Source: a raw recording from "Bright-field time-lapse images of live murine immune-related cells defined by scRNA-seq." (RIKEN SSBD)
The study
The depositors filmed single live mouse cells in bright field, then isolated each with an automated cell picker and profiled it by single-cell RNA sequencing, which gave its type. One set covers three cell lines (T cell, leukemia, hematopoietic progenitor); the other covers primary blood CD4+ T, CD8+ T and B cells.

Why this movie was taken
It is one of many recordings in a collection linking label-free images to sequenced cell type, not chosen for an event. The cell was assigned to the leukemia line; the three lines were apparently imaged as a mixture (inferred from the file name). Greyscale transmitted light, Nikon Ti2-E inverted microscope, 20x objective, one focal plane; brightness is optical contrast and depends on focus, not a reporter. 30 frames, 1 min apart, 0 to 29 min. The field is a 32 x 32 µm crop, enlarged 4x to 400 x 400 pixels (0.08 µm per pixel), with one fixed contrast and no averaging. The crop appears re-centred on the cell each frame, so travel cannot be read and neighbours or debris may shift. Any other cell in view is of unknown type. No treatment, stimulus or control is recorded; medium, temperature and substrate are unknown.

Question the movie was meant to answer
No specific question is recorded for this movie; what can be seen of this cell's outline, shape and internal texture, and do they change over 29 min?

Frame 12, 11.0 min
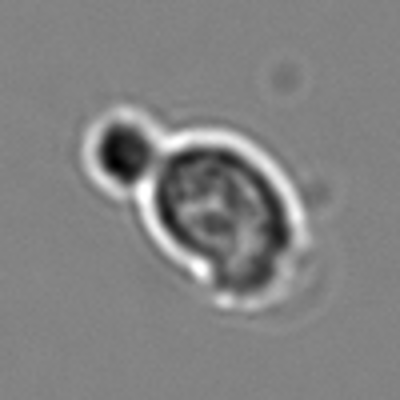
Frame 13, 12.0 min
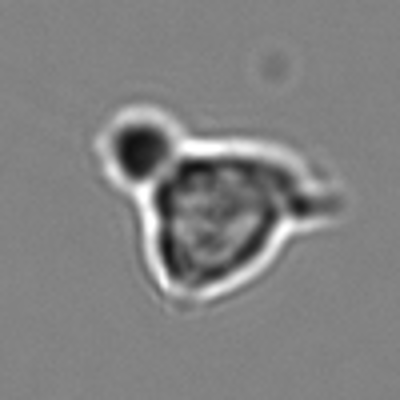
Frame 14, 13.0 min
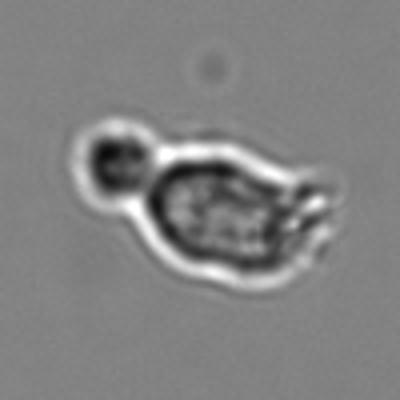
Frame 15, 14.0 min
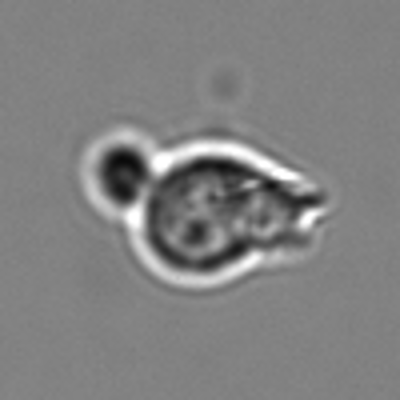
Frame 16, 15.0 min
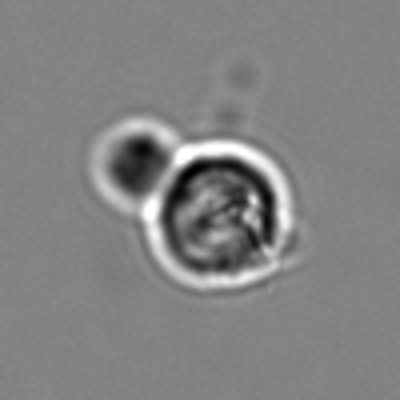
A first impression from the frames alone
Debris may act as a position reference and hint that the cell travels front-first with the lobe trailing, in bursts. The notes treat travel as unreadable because the crop is re-centred. One speck is visible in nearly every frame from 11 min. It shifts by very roughly 20 µm relative to the cell by 24 min, from the side beyond the front half toward and past the lobe. If the speck is on the substrate, the cell moved away from its lobe, as a crawling cell with a rear uropod would. The shift is uneven: about 5 µm at 12-13 min, about 12 µm in two steps at 19-21 min when the body is stretched, little at 21-24 min when it is rounded, and a partial reversal when the lobe swings at 25 min. A second speck shifts by a similar amount between 17 and 20 min, which argues against one particle drifting alone. The two specks do not agree between 11 and 15 min, so at least one may float, and shared flow or crop jitter could imitate travel.

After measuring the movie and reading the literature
Hidden background shows the leukemia cell travels lobe-last
Although each picture was re-centred on the cell, a faint fixed background lets its path be rebuilt: this one leukemia cell hardly moved for 10 minutes, shifted about 11 micrometres in one minute, then went on in uneven steps, mostly with its round lobe at the back, as crawling white blood cells usually do.

White blood cells that crawl push a ruffling front forward and drag a rounded tail, the uropod. This leukemia cell has a ruffling side and a dark lobe roughly opposite, but each frame is re-centred on it. The first reader used two faint specks to suggest that it travels lobe-last, in bursts.

What could not be settled comes first. There is no uncropped field, flow tracer or uropod marker. The 10-11 min jump has no reference known to sit in the dish. In this cell, step-by-step matching of lobe axis to travel is not significant (p = 0.09).

What is seen is firmer. The empty background carries a weak fixed texture that registers in 29 of 29 intervals (r 0.59-0.77, unrelated pairs at most 0.47), and one-, two- and three-minute shifts agree. In its coordinates speck 1 and a large smudge stand still. The reader's single speck is two, swapped at 20-21 min, yet the reader's total is right: 19.6 µm for 11-24 min.

The path is 35 µm net. The cell barely moved for 10 min, shifted 11.2 µm in one minute, and advanced 10.9 µm at 19-21 min. Steps over 2 µm point away from the lobe in 9 of 9 cases with the lobe read at the end of the step, 7 of 9 at the start. Progress along that axis survives removal of the jump (p = 0.03 or 0.002). Speed is not tied to stretching and successive speeds are uncorrelated, so 'bursts' means only uneven steps.

Could cropping or drift produce this? Crop and outline tracks agree within 0.3 µm net. The texture may belong to the optics. However, around 18-21 min a particle that is not optical dust moved about 2 µm while the cell moved about 12 µm.

Three other lobed cells, two leukemia and one progenitor, also travel lobe-last in 84-95% of larger steps, lobe at end. In the progenitor the lobe swings and travel follows (cosine 0.74 against 0.16). One round leukemia cell stays put, net 0.9 µm.

Against a purely internal cause, 4 of 4 displaced lobed cells end on the same image side (p = 0.01; with the T cell, 0.09). An external bias is possible.

Uropod-trailing migration of leukemic cells is established; PMC9763939 is the nearest paper opened. The record reports no travel. The biology is ordinary; what remains is a way to recover tracks in this dataset.

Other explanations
1. External bias (flow, tilt, gradient) carrying or orienting cells: about 14% as main cause. For: all 4 of 4 displaced lobed cells, from four plates, end down or right-down in the image (36, 85, 54, 42 degrees), p = 0.01. With the T cell added (5 cells) p = 0.09; pattern noticed after the fact. Against: in the one progenitor cell travel turns with the lobe; at 18-21 min nearby speck 2 hardly moved while the cell went about 12 µm; the round cell stayed. Bias and crawling can coexist.

2. Dish or stage drift with texture and specks in the optics: about 4%. For: near-integer shifts suggest texture tied to camera or optics; the jump has no dish-side reference. Against: speck 2 at 18-21 min; the round cell in another plate stays within about 1 µm net. Without the jump the net is still 23.6 µm.

3. Crop or outline change: about 2%. Crop and outline-centroid nets agree within 0.3 µm. It may add to the 24-25 min step, when the lobe swings to the top.

4. Floating debris causing the shift: rejected for speck 1 and the smudge; partly true for speck 2 before frame 21.

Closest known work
Nearest: PMC9763939 (passages opened). Same: leukemic B-cell line MEC-1 with pronounced uropods migrates, filmed live; it also warns that protrusive cells inflate path length. Differs: human lines confined under agarose, full-field tracking.

PMC7010256 (passages opened). Same: polarised CLL cells with leading edge and uropod are more motile than round ones. Differs: human primary cells, with or without CpG.

PMC11355451 (passages opened): background alignment of bright-field frames to remove stage drift. Here similar alignment recovers travel from cell-centred crops.

PMC3995717 (opened, no matching passage): CLL amoeboid motility, title and abstract only. PMC13741953 (abstract only): leukocytes crawl upstream under shear, a lead for the shared direction.

Left as new: only that tracks can be rebuilt in this dataset, and a possible shared direction in 4 cells.

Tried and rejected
- My first draft said speck 2 moved up-left in frames 14-21, opposite to the cell. Wrong: it moved left and slightly down, opposite only in x. Its 'up-left' came from linking it to a frame-12 speck, a link I cannot prove.
- My first draft called the interpretation supported; bursts tied to stretching fail and lobe coupling is not significant in the main cell, so partly supported.
- Lobe position at the START of a step predicts travel no better than time-shuffled axes in 3 of 3 leukemia cells (p above 0.8). At the END it does in 2 of 3 (p 0.0008-0.03), not in the main cell. In the progenitor both do.
- Unmasked registration failed at 10-11 min. Speck-masked it gave r 0.59, the lowest of all, confirmed by cross-gap pairs (r 0.59-0.75) whose overlap is small. A few other cross-gap pairs gave false peaks (r 0.34-0.44).
- Pixel-noise test for sensor or dish texture: no usable peak (r below 0.1), uninformative.
- Several large steps in plate14_52 and plate11_1 register weakly singly; those tracks rest on multi-lag fits, maximum residuals 0.89 and 1.07 px.
- Successive speeds are uncorrelated (-0.07), so no sign of multi-minute bursts.
- Checks saturated and hid the specks.

